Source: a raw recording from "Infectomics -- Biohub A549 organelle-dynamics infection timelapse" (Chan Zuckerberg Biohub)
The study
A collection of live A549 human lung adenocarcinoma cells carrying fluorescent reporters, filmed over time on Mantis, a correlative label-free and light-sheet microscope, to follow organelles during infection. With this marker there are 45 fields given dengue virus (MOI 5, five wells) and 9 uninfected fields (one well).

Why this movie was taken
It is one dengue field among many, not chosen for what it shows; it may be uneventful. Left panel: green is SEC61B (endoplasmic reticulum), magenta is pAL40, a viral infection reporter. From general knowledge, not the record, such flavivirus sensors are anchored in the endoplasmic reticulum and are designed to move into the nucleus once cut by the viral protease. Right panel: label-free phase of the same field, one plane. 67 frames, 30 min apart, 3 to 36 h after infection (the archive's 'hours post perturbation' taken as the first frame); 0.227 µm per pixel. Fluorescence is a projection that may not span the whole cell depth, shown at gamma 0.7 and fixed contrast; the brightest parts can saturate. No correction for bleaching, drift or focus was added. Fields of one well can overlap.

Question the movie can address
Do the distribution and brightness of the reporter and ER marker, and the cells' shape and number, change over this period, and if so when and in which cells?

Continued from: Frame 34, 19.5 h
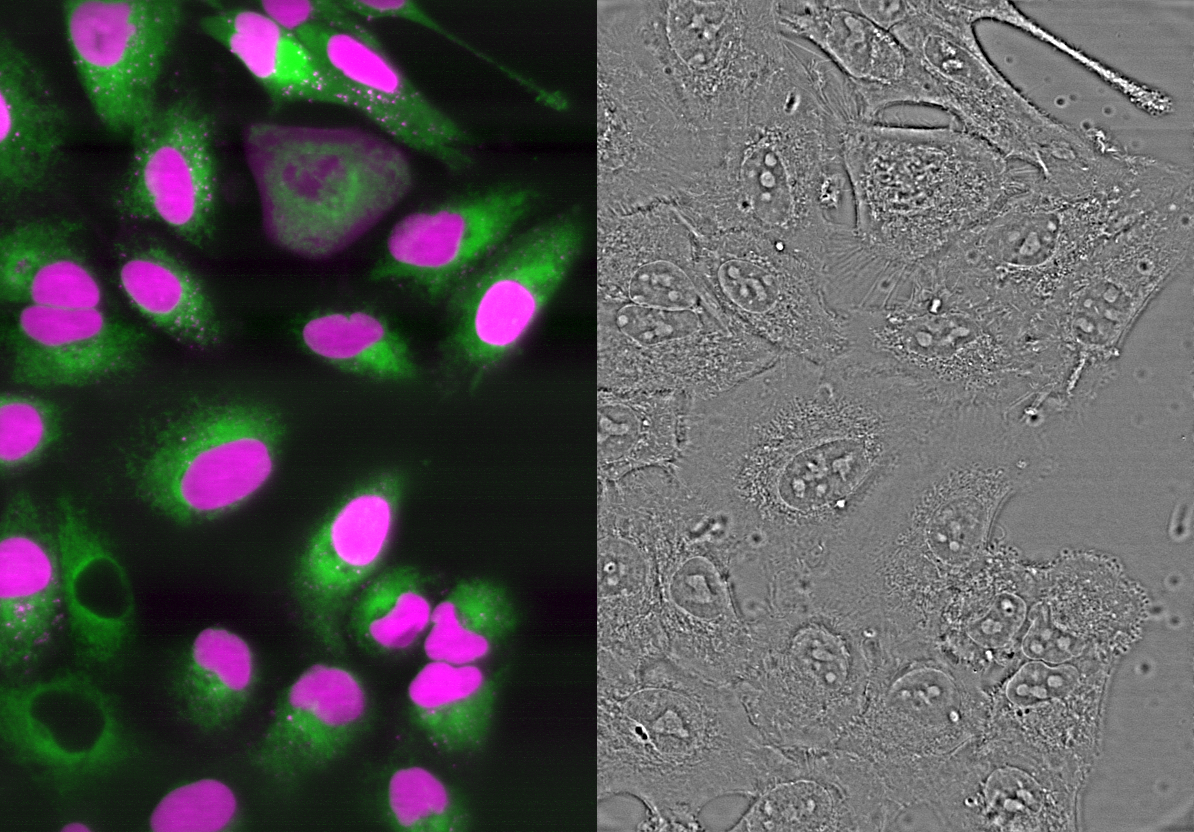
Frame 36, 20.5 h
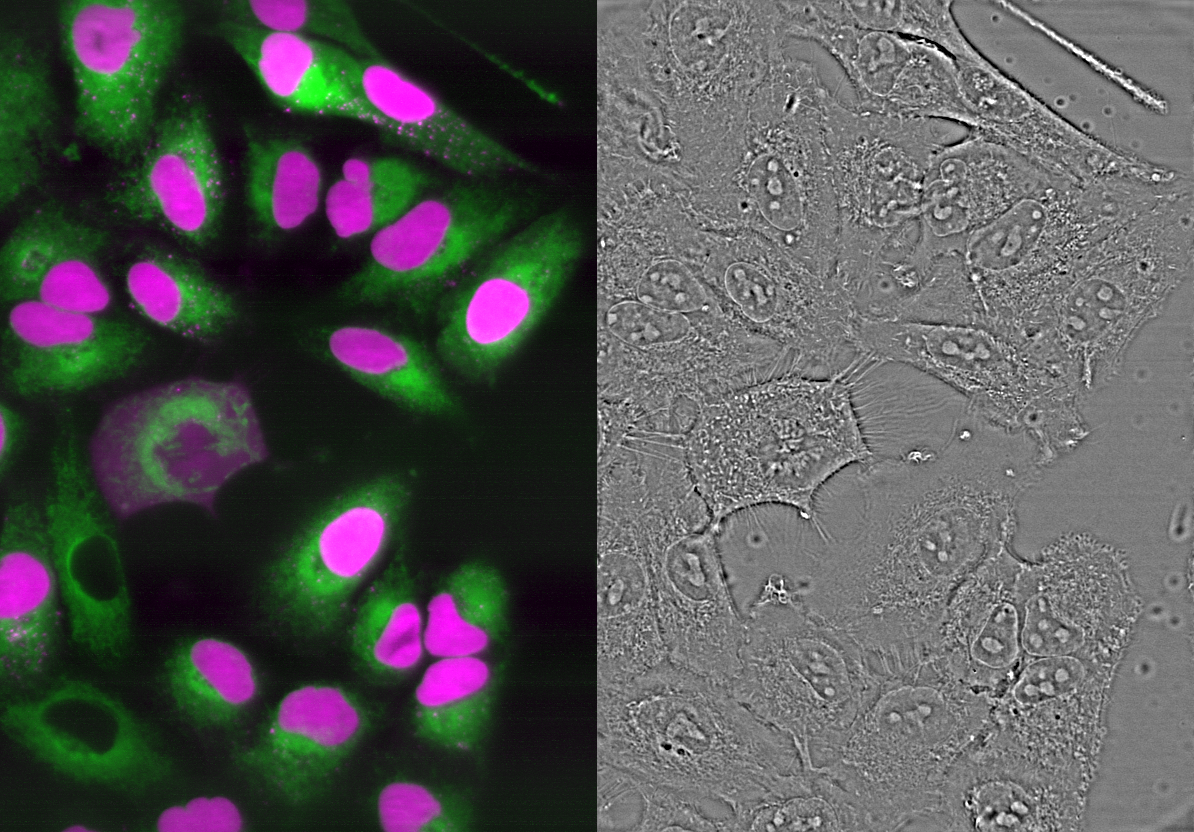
The upper-group cell completes division, confirming that its dimming was mitotic mixing rather than nuclear rupture. At 20 h it is two rounded daughters with pAL40 still spread through them. By 20.5 h the daughters have respread and concentrated reporter in their nuclei, so rebuilt envelopes restore import within about 30 min. One daughter's nucleus has a side lobe, perhaps from uneven envelope reassembly or chromosome segregation, or simply folding.

The large central cell now enters mitosis. Its nucleus was intact and reporter-filled at 20 h. By 20.5 h pAL40 floods the cell to its margins, while SEC61B forms a thick crescent around an ER-poor centre, as when ER is pushed aside by the spindle. The cell contracts, leaving retraction fibres on newly bared substrate. If it descends from the cell that was in mitosis at 3 h and had divided by 3.5 h, its cycle took roughly 17 h, suggesting little delay from any infection.

The reporter-poor daughters stay dark, and interphase ER shows no clear collapse.

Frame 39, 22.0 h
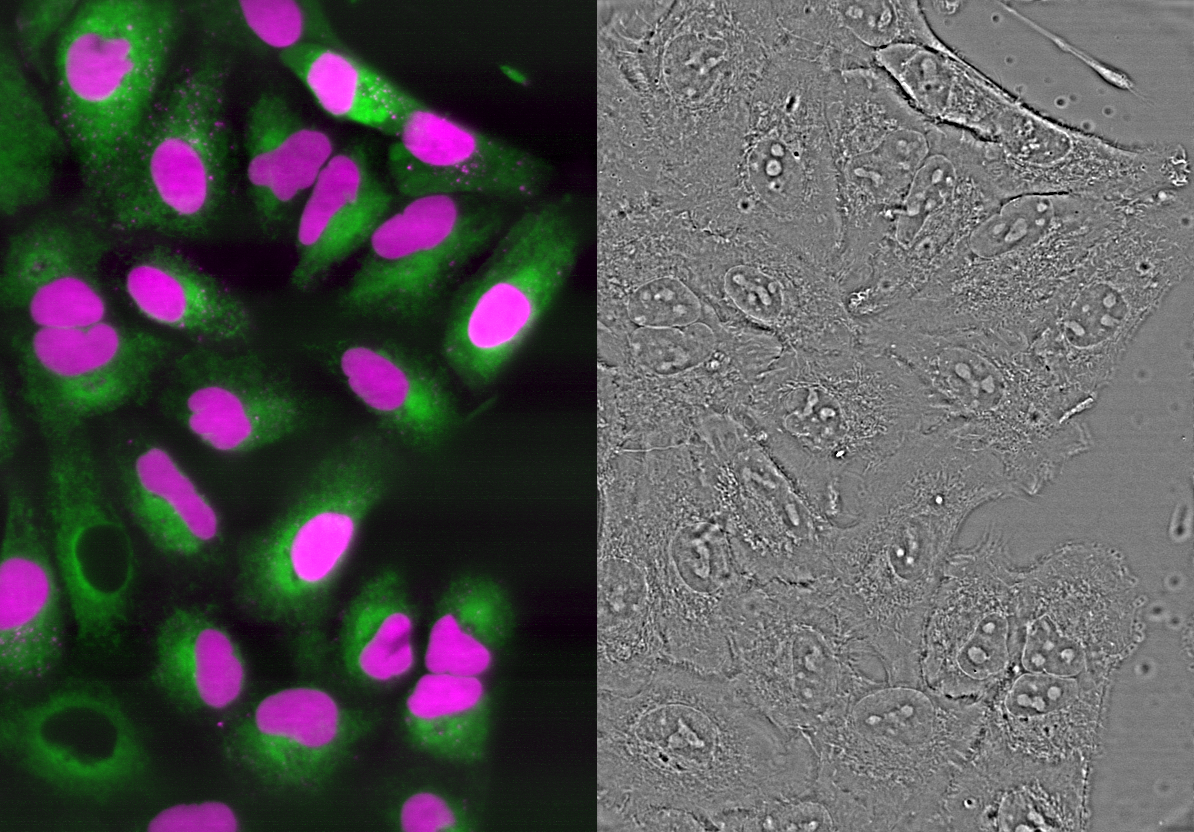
The central cell finishes dividing, and its daughters rebuild nuclei that draw pAL40 back in, extending the pattern that reporter accumulation does not block mitosis. At 21 h both small nuclei are already enriched, but a diffuse pool still reaches beyond the compact SEC61B network to the cell margins. By 21.5 h that pool has largely cleared and the nuclei have enlarged, so this gain is mainly re-import rather than proof of new cleavage. The ER spreads out again as the daughters flatten, and neighbouring lamellae help cover the bare substrate the mitotic cell had exposed.

The side lobe in the upper-group daughter merges back into the nuclear outline by 22 h, favouring a reversible fold over a separated chromosome fragment. Another central nucleus indents at 21.5 h and smooths by 22 h, probably under cytoskeletal forces as cells move.

Elsewhere, nuclear pAL40 is broadly steady, the reporter-poor daughters stay dark, and interphase ER shows no collapse.

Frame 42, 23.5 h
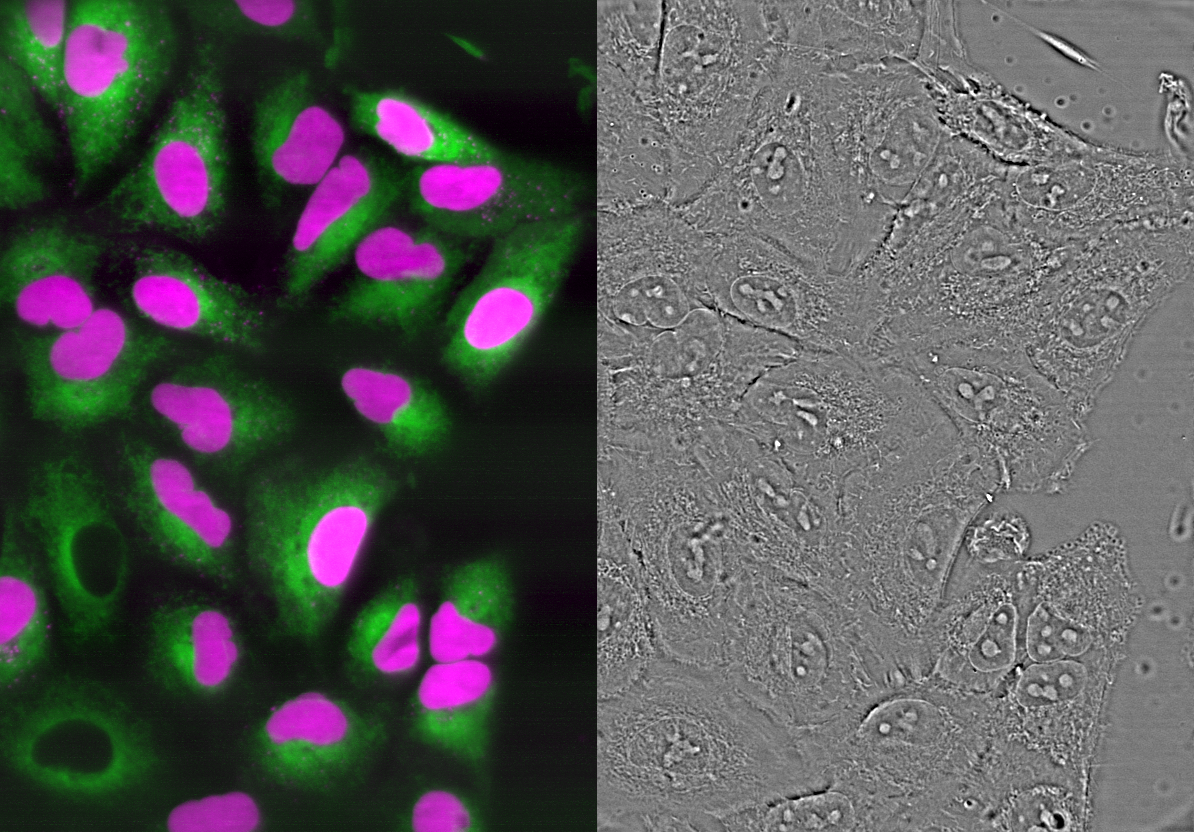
No cell divides during this interval, and the clearest change is in nuclear shape. The central nucleus goes from a shallow notch to a deeply heart-shaped outline by 22.5 h, then becomes bilobed and elongates. Two neighbours indent by 23.5 h, one cupping around the dense SEC61B zone beside it, while an upper-group nucleus loses its lobes and smooths. Cytoskeletal forces, perhaps around the centrosome region in the cupped nucleus, probably drive this; nothing here links it to dengue. pAL40 stays confined even in the folded nuclei, so their envelopes remain sealed to the reporter.

At the open area, the leader's lower daughter loses its broad lamella to a smooth, concave edge by 22.5 h, and its nucleus is flattened along that side by 23 h, consistent with tension in a contractile edge. The ruffled, almost unlabelled body in the gap from 23 h may be retracted lamella or debris.

Nuclear pAL40 is otherwise broadly steady, the reporter-poor daughters stay dark, and SEC61B shows no collapse.

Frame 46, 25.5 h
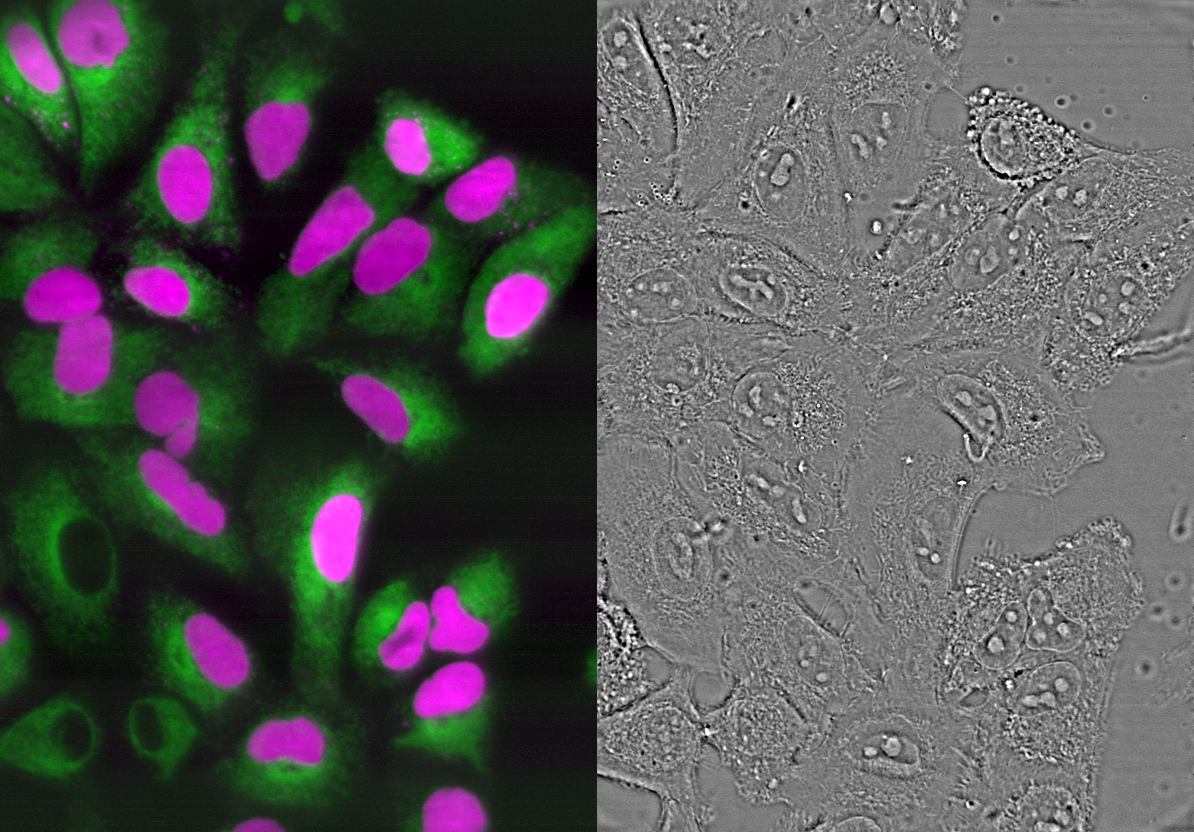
One reporter-poor cell now divides, completing a cycle of about 20.5–21 h since its parent's division. At 24.5 h it is still spread. By 25 h it has contracted around a mid-cell chromosome plate, with compact SEC61B around an ER-poor centre, and by 25.5 h two daughters already have SEC61B-outlined nuclei. Both still lack pAL40, so the deficit passes to another generation. Its sister remains in interphase, so cycle timing varies even within this lineage, and this says nothing about infection.

Nuclear folding continues: one left-central nucleus goes from notched to lobed and, by 25.5 h, has a narrow-necked side lobe, while an upper-group nucleus smooths. Both retain pAL40.

The SEC61B-bright cell at the upper free edge shortens and its margin becomes heavily beaded by 25–25.5 h. Its nucleus is intact and more compact, suggesting retraction with blebbing or ruffling; early stress or pre-mitotic rounding are possible. Elsewhere nuclear pAL40 is steady or slightly paler, consistent with a plateau, though bleaching or nuclear flattening could contribute.

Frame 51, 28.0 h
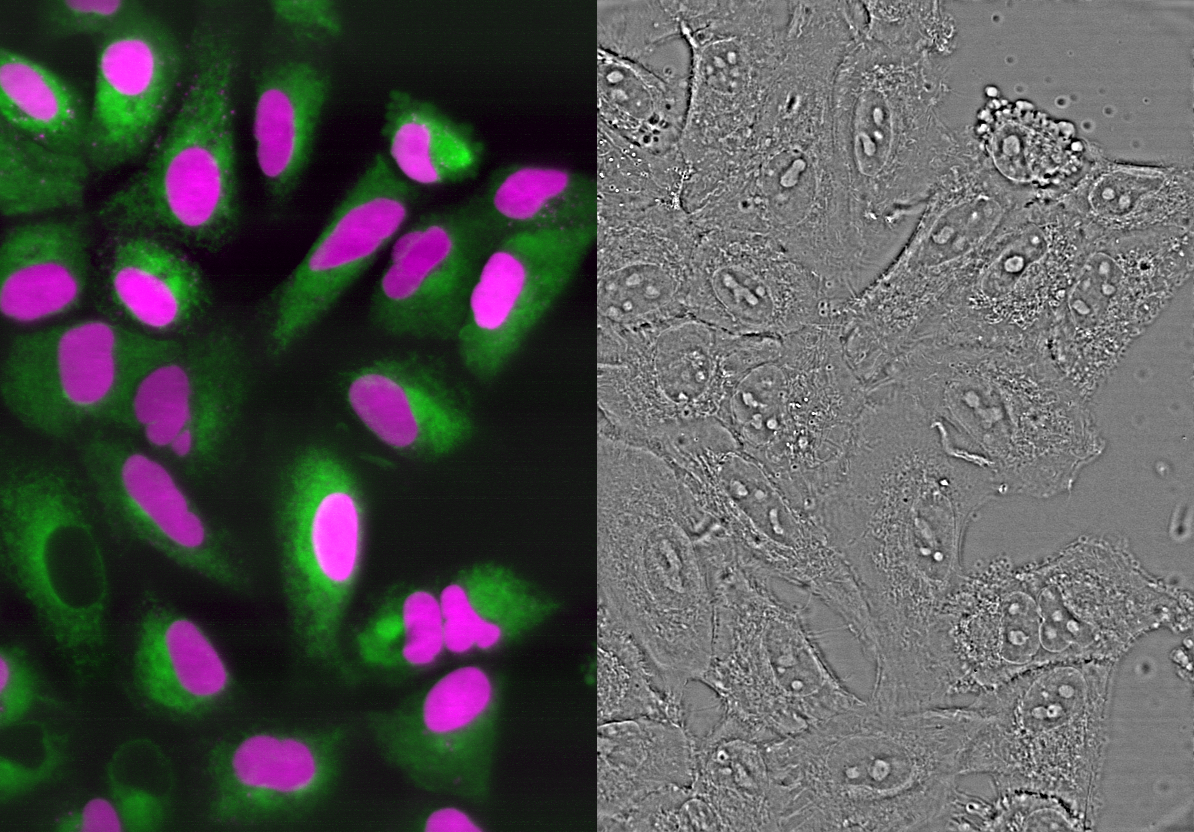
Division continues in reporter-positive cells, while one cell at the upper free edge now looks stressed. The SEC61B-bright upper-left cell has an intact, pAL40-filled nucleus at 26 h. By 26.5 h it has narrowed and the reporter floods its cytoplasm. A small nucleus is regaining signal at 27 h, and by 27.5 h it is bright and compact, with what is probably its sister at the field edge. A cell at the lower edge is rounded with dispersed reporter at 27 h and has a compact bright nucleus at 27.5 h, probably dividing too. This is again redistribution and re-import, not evidence of new cleavage.

The beaded cell stays contracted for the whole interval without dividing, which weakens pre-mitotic rounding. Its blebs enlarge, and the dense SEC61B zone it already carried while spread is now pressed against an increasingly indented nucleus, so contraction and thickening may explain more of this than new ER rearrangement. pAL40 remains concentrated in the nucleus, so death is not shown. Contractile blebbing, early injury or an infection effect all remain possible.

Vacuoles crowd a left-margin cell at 26–27 h and the dividing cell's neighbour at 27–28 h. The narrow-necked nuclear lobe persists, and another upper-group nucleus becomes smaller and creased. The reporter-poor daughters respread, still dark.

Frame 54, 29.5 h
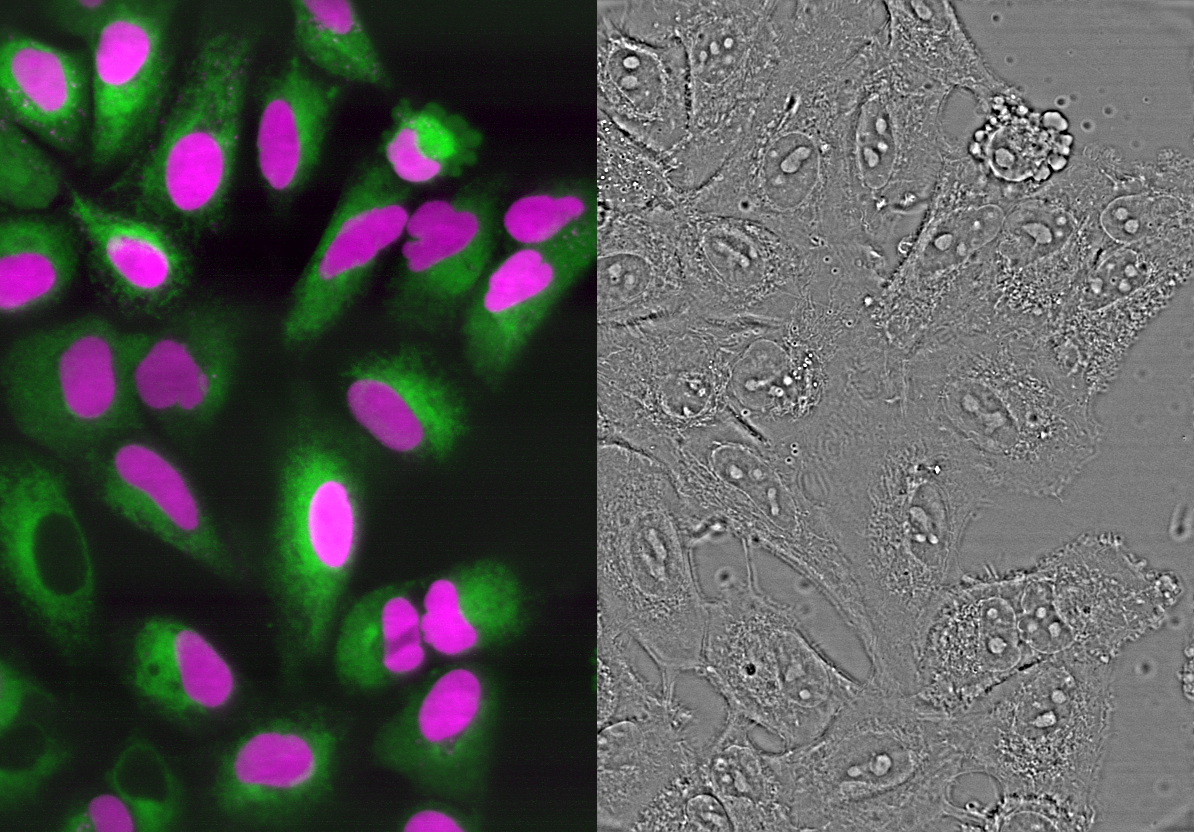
The beaded cell at the upper free edge shifts further toward injury or early death. Its body becomes rounder, small blebs give way to larger rounded ones by 29–29.5 h, and SEC61B extends into some of them. The dense ER mass presses its nucleus into a crescent. pAL40 remains nuclear without obvious fragmentation, so death is still unproven; sustained cortical contraction remains possible, and dengue cannot be assigned as the cause.

Nuclear folding proves reversible again: the narrow-necked lobe in the left-central cell shortens from 28.5 h and merges into a broad, notched nucleus by 29.5 h. Meanwhile, an upper-group nucleus becomes strongly lobed and its right-hand neighbour notches, both retaining pAL40. Shifting cytoskeletal forces are the likely cause.

Beside these nuclei, a taut free edge gives way to a ruffled lamella by 29 h, so these cells remain able to spread. No division is evident, nuclear pAL40 is broadly steady, and reporter-poor cells stay dark.

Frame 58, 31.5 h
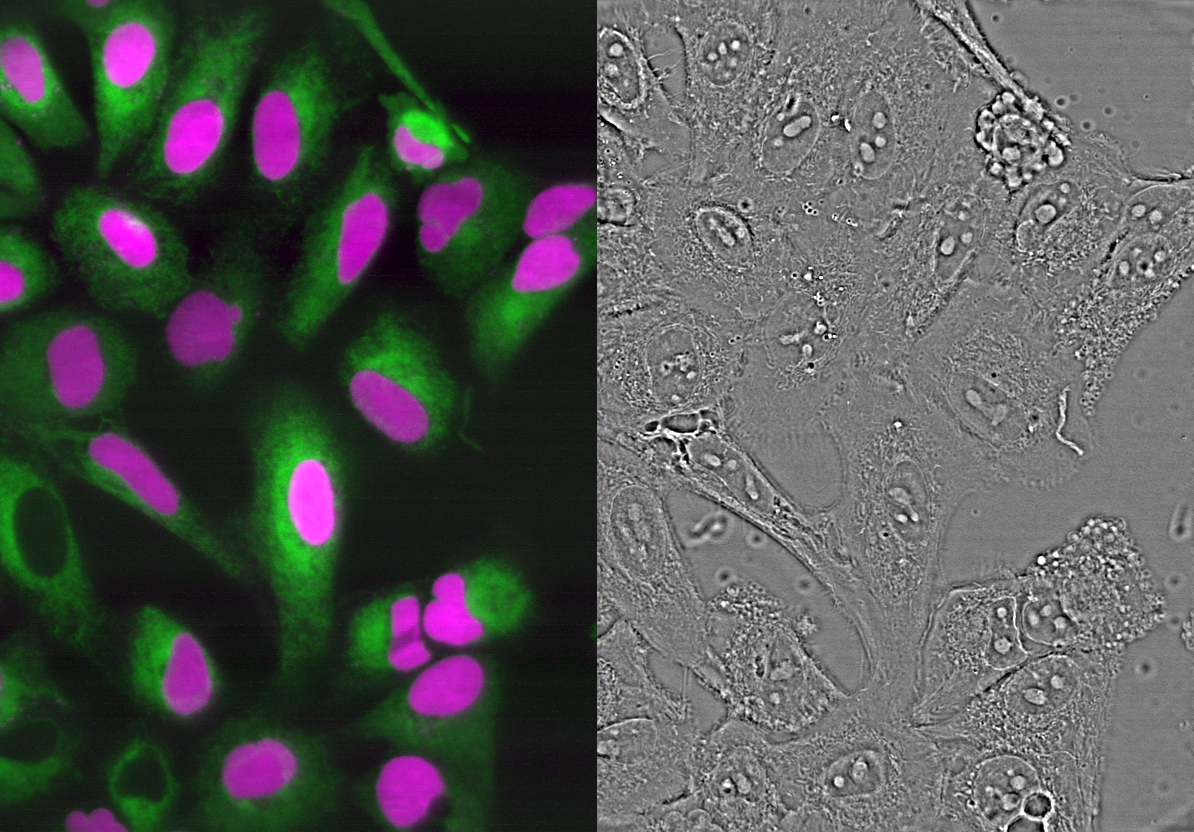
Some cells take up or rework membrane while others respread, and no cell divides. The elongated left-central cell begins ruffling at the end away from the open area by 30 h, then fills with vacuoles that coarsen into a few large ones by 31.5 h. SEC61B forms a lace around ER-free spaces there, so the vacuoles probably displace the ER rather than arise from it. As with the earlier transient episodes, macropinocytosis fits best. A lower-edge cell also shows large vacuoles beside its nucleus from 30.5 h; nothing ties either to dengue.

The compact upper-left cell spreads by 30–30.5 h and its ER opens into a visible network, so that cell's shape largely sets how dense SEC61B looks.

The beaded cell stays contracted and blebbing. Its pAL40-filled nucleus is smaller, dimmer and more deeply indented at 31.5 h, consistent with worsening injury, although the signal has not clearly spilled out and overlying ER could contribute. Elsewhere nuclear pAL40 is fading slightly, by close to a tenth and in nearly every nucleus. So uniform a loss fits bleaching or dilution better than a change in protease, and it shows that new cleavage no longer outpaces loss. Reporter-poor cells stay dark.

